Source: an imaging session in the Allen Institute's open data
# Visual cortex barely notices when a mouse stops working, but changes within a second when it stops running

Thirty-four minutes into an hour of watching pictures for water, this mouse gave up. It had caught 102 of 125 picture changes, and it caught one of the remaining 149. But it kept running in bouts, at the same speed as before. That separates two things that usually go together: doing a task and moving.

Neurons in its primary visual cortex followed the movement. While the mouse ran, they answered their preferred pictures almost as strongly as when it had been working. When it stood still, those responses halved, and the same pictures pushed a band of deeper cells below their resting activity. The session also exposed a gap in the mouse's skill. It kept missing one picture that the recorded cells identified reliably but answered with very little total activity.

## The circuit and the experiment

Primary visual cortex (V1) receives the eye's signals through the thalamus, chiefly in layer 4. Layer 4 drives layers 2 and 3 above it, which feed other cortical areas and layer 5 below, a major output to the rest of the brain. Layer 1, at the surface, holds a few inhibitory cells. At every stage, local inhibition and the animal's state set how much of a signal gets through.

The mouse, a six-month-old female, made the calcium indicator jGCaMP8s in the cell bodies of both excitatory and inhibitory neurons, which cannot be told apart here. A two-photon microscope followed 3,090 cells in a patch 400 µm wide, at eight depths from 22 to 265 µm, about 11 times a second. Activity is given as a percentage change in fluorescence from a cell's baseline, an indirect measure of firing. Below, "upper cells" lie at 63–138 µm and the "deep band" at 195–222 µm.

The mouse was at a late stage of training, so the eight natural images were presumably familiar. One image flashed for 250 ms every 750 ms, repeating until another replaced it. Licking after a change earned water (the first five rewards were free), and licking early postponed the change. While working, the mouse answered in a median of 0.50 s and also licked at 19% of the repeats where a change could have come. Five minutes of grey screen preceded and followed the task, and a film ended the session. Why the mouse quit is unknown, though it had by then received about 0.3 ml of water.

As expected of V1, most cells (74%) responded differently to different images. At least one image clearly excited 27% of upper cells and 66% of the deep band. A similar rise with depth is known for gratings (O'Herron and colleagues, 2020). All measurements below come from this one session; other work is named as such.

## Quitting leaves the image code nearly intact

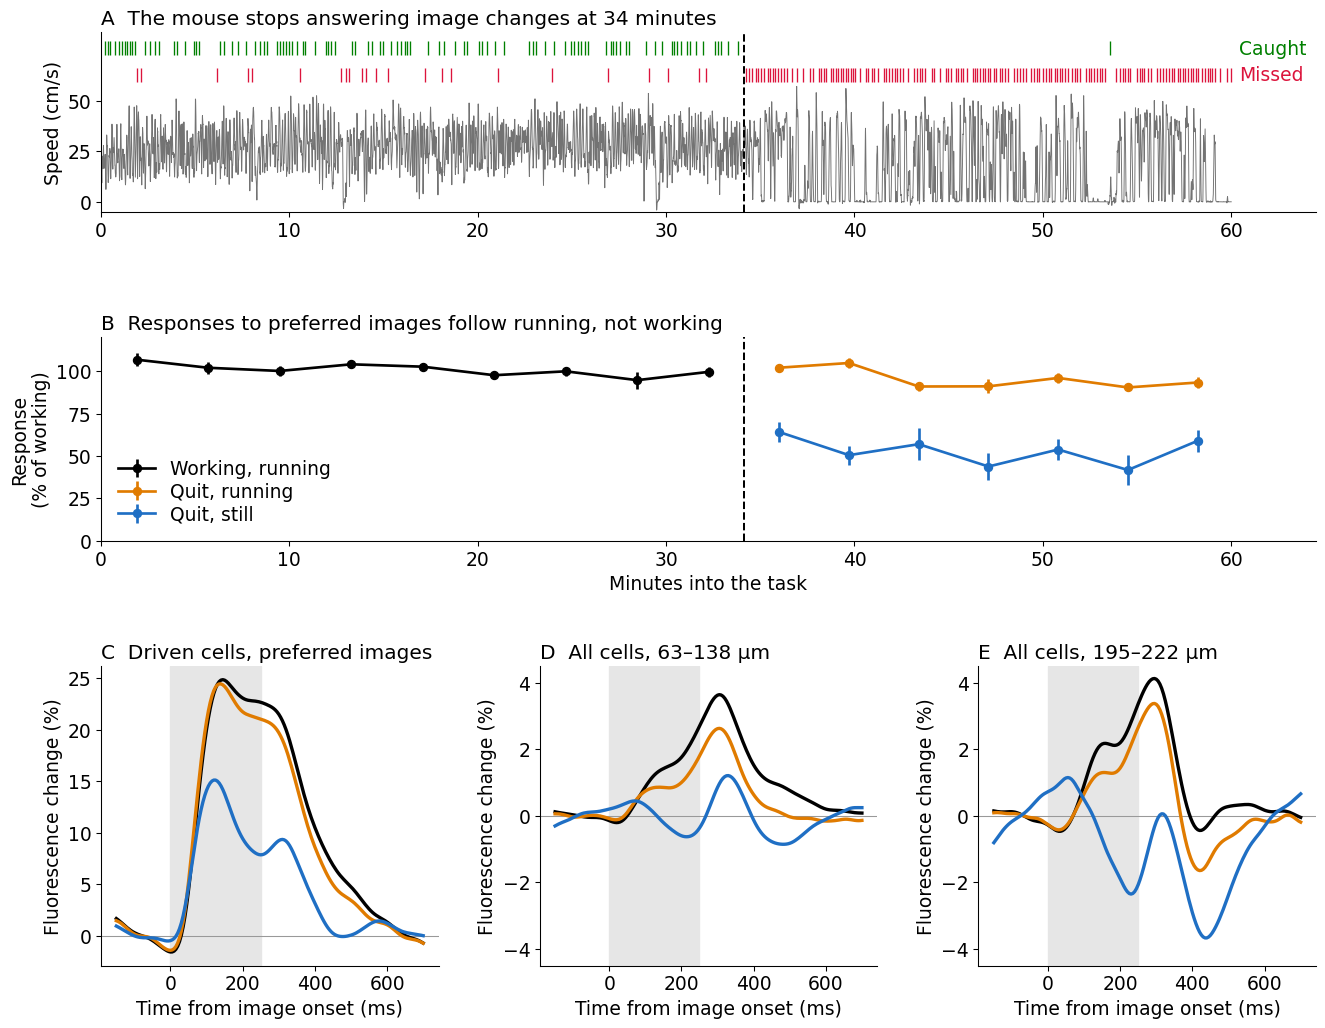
The mouse almost never stood still while working. After quitting it was still for 35% of flashes, and when it ran it averaged 34 cm/s, as before (panel A; grey bands in the lower panels mark the image).

The clearest comparison comes from 649 strongly driven cells, identified on a separate set of flashes. A repeat of a preferred image raised their fluorescence by 21.0% while the mouse worked and by 20.3% when it ran without working (panels B and C). Ninety cells drawn at random from the whole patch identified the image on 88% of held-out flashes in both conditions, where guessing gives 12.5%.

Some things did weaken. The response averaged over all cells, including those weakly driven, was a quarter smaller after quitting. Upper cells lost 17% of their response to a newly changed preferred image. But both declines fit a gradual slide through the hour, with no detectable step when the mouse quit. Habituation or fading fluorescence could explain them as well as lost motivation could.

The likely reading is that a running mouse keeps V1 in an alert state whether or not it wants the reward. Whether working alone would do the same is untested, since the mouse hardly ever worked standing still. The decision to stop licking was probably made elsewhere in the brain.

## Standing still cuts each response short

In the still mouse, the driven cells gave only 52% of their running response. They lost most in the later part of the flash, keeping 69% of the response at around 100 ms but only 42% at around 200 ms. Identification of the image by 90 cells fell from 88% to 69%.

The population as a whole changed its time course (panels D and E). During running, activity built through the flash and peaked just after it ended. During stillness it rose briefly, fell to a trough at 230 ms, rebounded at 330 ms and fell again at 450 ms. Rises and falls cancelled, leaving no net response. The deep band reversed sign: late in the flash it stood 1.6% above its preceding level during running and 1.9% below it during stillness.

This behaved more like a switch than a dial. The driven cells' late response was 22% during fast running and 19% during a slow walk. Within the first second of a halt it was already 9%, and longer rests lowered it little further. That drop is too quick for drowsiness or drift, although without a record of the eyes, running cannot be separated from the arousal or shifts of gaze that accompany it. The deep band's late response was lower in stillness in 60 of 75 sequences where the same image repeated through both states. Its troughs were also present in the uncorrected fluorescence, and larger in cell bodies than in the surrounding tissue.

Electrical recordings have shown that V1 neurons shift from transient to sustained responses during locomotion, and that population activity oscillates more at rest (Horrocks, Rodrigues and Saleem, 2024). Familiar stimuli can also set off a rhythm near 5 Hz (Gao, Lim and Chubykin, 2021). The troughs here are about 220 ms apart, which would fit. However, the flash lasted 250 ms, so one dip after the image appears and another after it vanishes would look much the same. In either case, a plausible cause is that each volley of input is followed by inhibition, or a pause in thalamic firing, which running counteracts.

## At rest, images push the deep band down

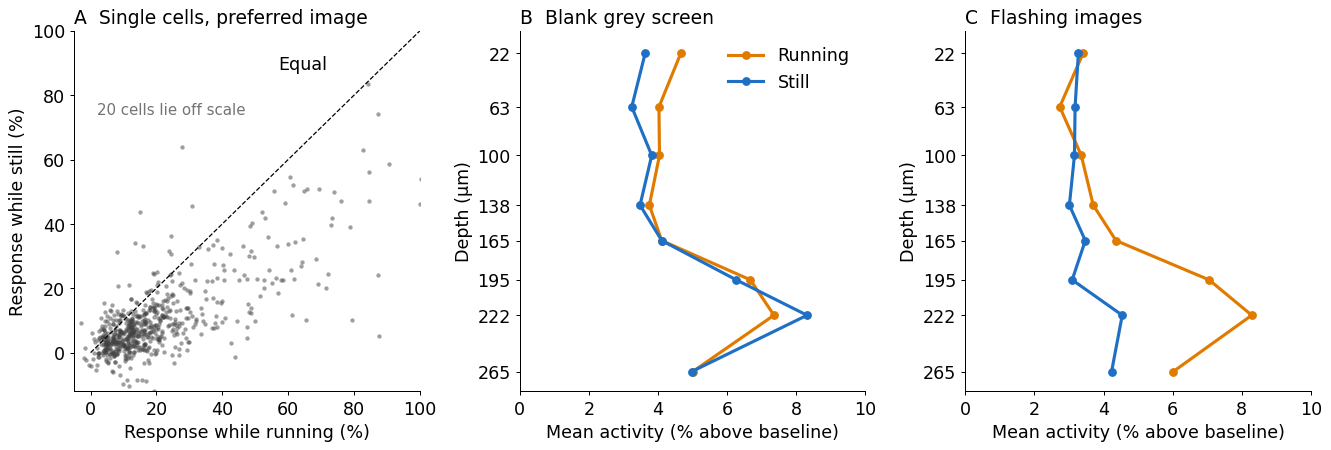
Stillness weakened most driven cells. Of the 649, 87% responded less to their preferred image and 48% significantly so. Only six responded significantly more (panel A). The middle half kept between 23% and 73% of their running response.

Overall activity told a different story, which depended on depth and on the screen. On blank grey, the deep band was the most active part of the patch, and running made no net difference: 7.0% above baseline when running and 7.3% when still (panel B). Running raised 15% of these cells and lowered 22%.

With images flashing, the band held 7.7% during running but sank to 3.8% during stillness (panel C). Now 48% of its cells were more active during running and only 8% less. Upper cells showed almost no net difference, with about a tenth moving each way.

What looks like excitation by running is therefore mostly a net suppression by images in a resting animal. The mouse happened to stay almost motionless as the flashes ceased, and the band's activity rose from 3.9% to 7.4%. The grey-screen comparison rests on only 105 s of stillness, including that episode.

Running did not abolish suppression. Even in the running mouse, at least one image lowered activity in 33% of the band's cells and a similar share at 265 µm, against 5% of upper cells. But only an active cell can show a dip, and the few upper cells that were busy on grey were suppressed nearly as often as busy deep ones (38% against 47%). Running did strengthen the rises: images that excited a cell in the band raised it by 11% during running and 3% at rest. A plausible mechanism is that these cells fire steadily and receive both excitation and broad inhibition from each flash, with inhibition winning at rest.

## A thin sheet answers first and also signals disappearance

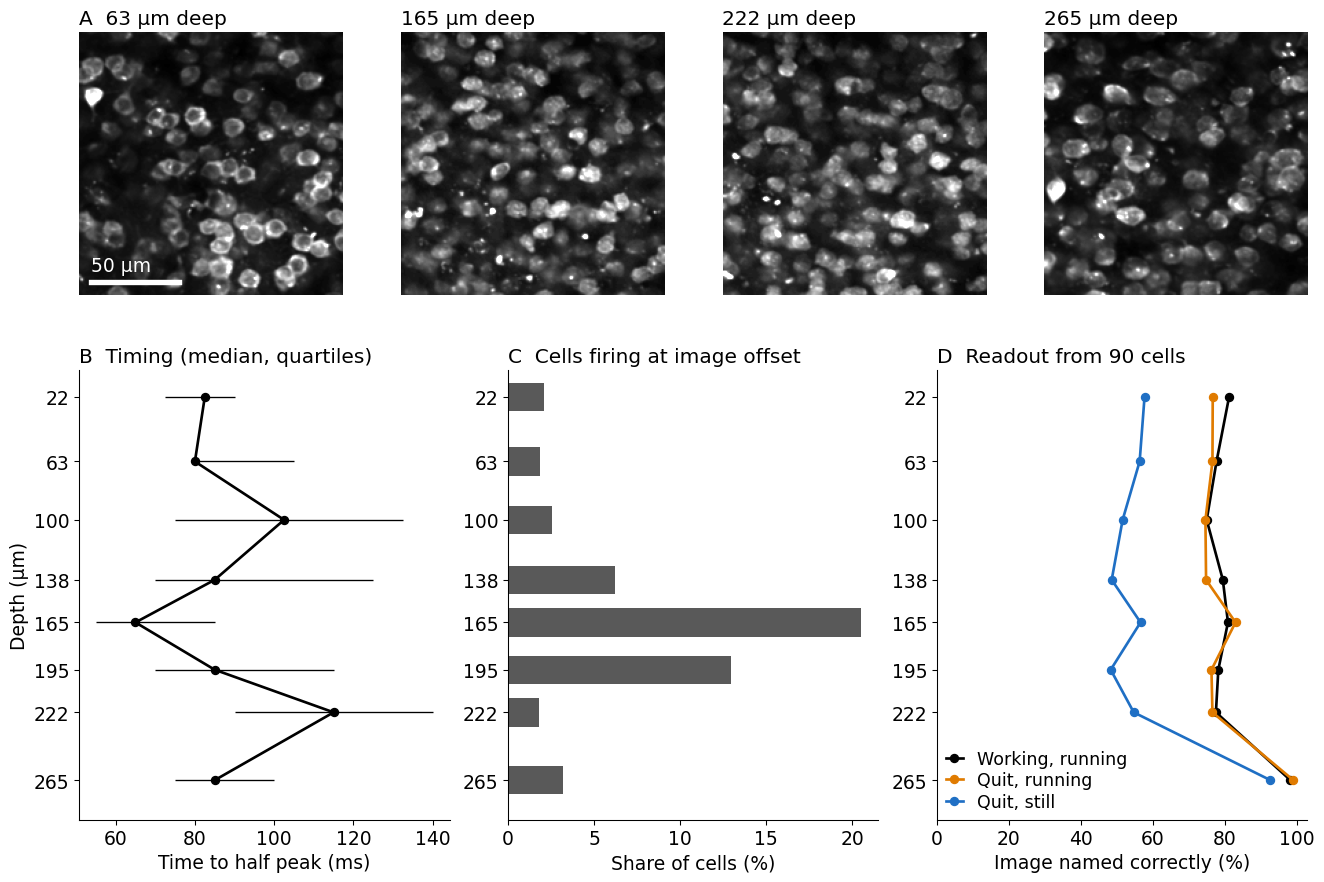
Responses did not simply travel up or down through the tissue. Because flashes fell at varying points in the microscope's scan, average responses can be timed more finely than single frames. Cells at 165 µm reached half their peak in a median of 65 ms. Upper cells took 90 ms, cells at 195 and 265 µm took 85 ms, and cells at 222 µm came last at 115 ms (panel B).

Each cell's timing was repeatable: separate halves of the trials correlated at 0.89 across 832 cells. The lead over upper cells held among responses of similar size. Cells at 138 µm, scanned at the same instant as those at 165 µm, still lagged them by 20 ms.

The early sheet also reported when an image vanished. One in five of its cells gave a fresh burst at image offset, compared with 13% at 195 µm and 2–6% elsewhere (panel C). Of 49 cells at 165 µm that answered both appearance and disappearance, only two preferred the same image for both events, where chance would give about six.

That is what cells close to the thalamic input should do. A cell tuned to local darkening would fire when an image with a dark patch appears, and when a different image with a bright patch gives way to grey. The sheet behaves like layer 4, although 165 µm is much shallower than layer 4 normally lies. The recorded depths may be underestimates, or the cortex may be thin or compressed here. The layer assignment is a guess.

## The deepest cells name the picture with the fewest neurons

At 265 µm the tissue looked different (panel A). Cell bodies were more widely spaced and larger, 12.7 µm across against 10–11 µm in the six planes above. Cell for cell, they also carried by far the best record of the image. Ninety of them identified it on 98–99% of flashes during running and 93% during stillness. The same number from any other depth managed 75–83% during running and 48–58% during stillness (panel D).

These cells did not escape the change of state, since their preferred responses fell to 55% at rest. They appear to start with enough margin to afford the loss. Their recordings were about as noisy as those of upper cells, and the smaller cells in the plane did nearly as well as the larger ones.

The upper layers still held the picture at rest, only spread more thinly: all 1,250 or so upper cells together identified it on 97% of still flashes. The size and position of the deepest cells suggest the top of layer 5. If so, they may pool that sparse code into a compact one. A larger calcium signal per spike could also contribute to their advantage.

## Changes still reach the legs after the licking stops

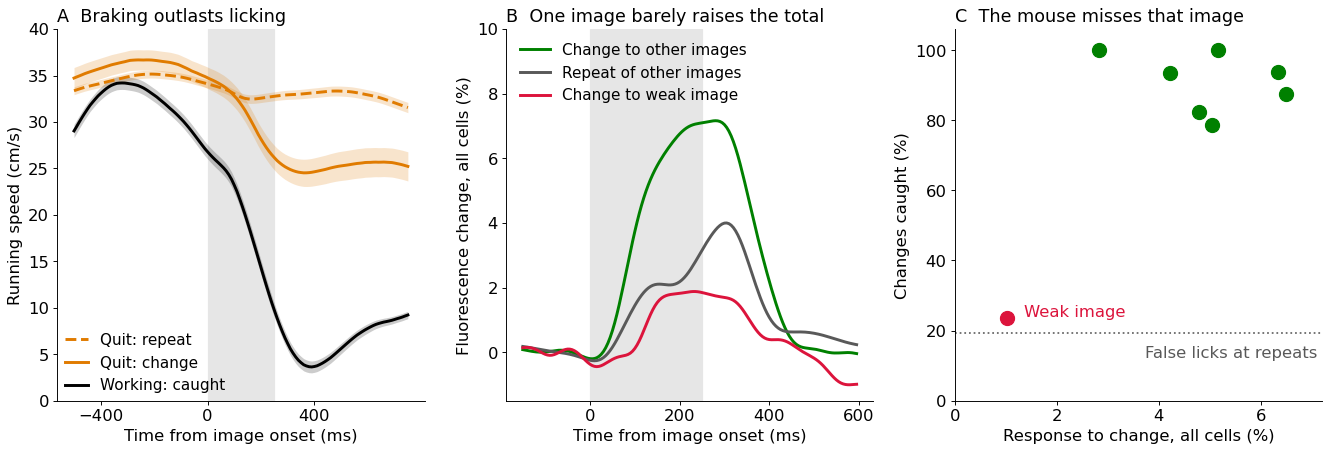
A changed image evoked 2.5 times the average response of a repeated one. Most of the advantage disappeared after one showing: driven cells fell from 33% on the first flash to 23% on the second, then settled near 20%. This is the familiar pattern of stimulus-specific adaptation, in which recently used pathways are thought to weaken, so that a new image finds fresh ones.

Upper cells favoured a new image more than the early sheet did, by a factor of 2.1 against 1.4. Cortex may therefore add to the adaptation it inherits. Much of that difference, however, reflected activity lingering between repeats in upper cells. Measured from a common baseline, the factors were 1.5 and 1.2.

The change signal outlasted the mouse's cooperation. Within the first quarter second, the pattern of activity across cells ranked a change above a repeat 95% of the time during work, 92% during later running and 81% during stillness.

Changes also still moved the animal. The working mouse braked by 28 cm/s before licking. After quitting, it still slowed by 11 cm/s at 82 changes it did not lick for, against 2 cm/s at repeats (panel A). This braking faded, from 17 cm/s in the first six minutes to about 8 cm/s in the last ten. For a given image, a larger cortical signal did not reliably bring harder braking, so V1's part in it is unproven. Nor did braking create the signal, which still picked out changes 86% of the time on 20 occasions with little or no slowing.

Another habit went much sooner. While working, the mouse slowed and sped up by 9.5 cm/s in time with the flashes, as if preparing to stop for each one. After quitting, that swing shrank to 1.5 cm/s. It seems to have stopped preparing for changes while continuing to detect them, perhaps through a well-practised or reflexive route to the legs.

## The mouse misses the image that makes the least commotion

Even while working, the mouse caught only 4 of 17 changes to one particular image, about its rate of false licks, against 98 of 108 changes to the other seven. It caught 16 of 18 changes away from that image, so the difficulty ran in one direction.

The same image stood out in cortex. Its arrival raised average activity by just 1.0% during the flash, compared with 5.0% for the others. That was less than the 1.7% evoked by a mere repeat of the other images (panels B and C). The weakness did not come from the absence of licking, because it persisted after the mouse quit (0.7% against 4.0%).

Yet V1 had registered which picture it was. Cells at 265 µm correctly identified the new image on all 23 changes missed during work, including all 13 misses of the weak image.

One guess is that downstream circuits listen for a surge in total activity and do not compare one image's identity with the last. Adaptation would make that shortcut work for seven images and fail for the eighth. The evidence is limited, though. It rests on one image, which may simply be faint, and one small patch of the visual field. The second-weakest image was caught 15 times out of 15. For a given image, responses did not differ detectably between caught and missed changes, and the cortical change signal did not predict false licks.

## Cells of the gaps, and a few extremes

About 7% of cells (216) grew more active during the grey gap before each flash, about half of them in the deep band. This looks like anticipation, but recovery explains it more simply. On average they climbed from 6% to 14%, close to their level on a prolonged grey screen, and climbed equally when the mouse ran after quitting.

The seven such cells at 22 µm, probably layer 1 inhibitory neurons, may be an exception. Most ramped less after quitting, even during running. The most striking rose by 21% across each gap during work and by about half that during later running, and it fell silent while the mouse drank. Inhibitory cells that make the peptide VIP are known to ramp between familiar images in this task (Garrett and colleagues, 2020). This cell's type is unknown, and it was even more active while the mouse ran on steady grey. Its ramp could reflect recovery, or the swings in running speed, as easily as expectation.

Three other cells show how much an average hides. One at 100 µm was a stillness cell, averaging 122% on the grey screen at rest and 7% during running. Only 13 cells strongly preferred stillness on both grey and flashing screens, against 66 that strongly preferred running. Another at 100 µm specialised in disappearance, peaking above 300% about 100 ms after its best image vanished and staying nearly silent on steady grey.

A third, at 63 µm, averaged only 2% through the task and barely answered the eight images. It then rose by 420–490% at the same moment in all ten showings of the film. Some quiet upper cells are probably waiting for a feature that eight pictures never supplied.

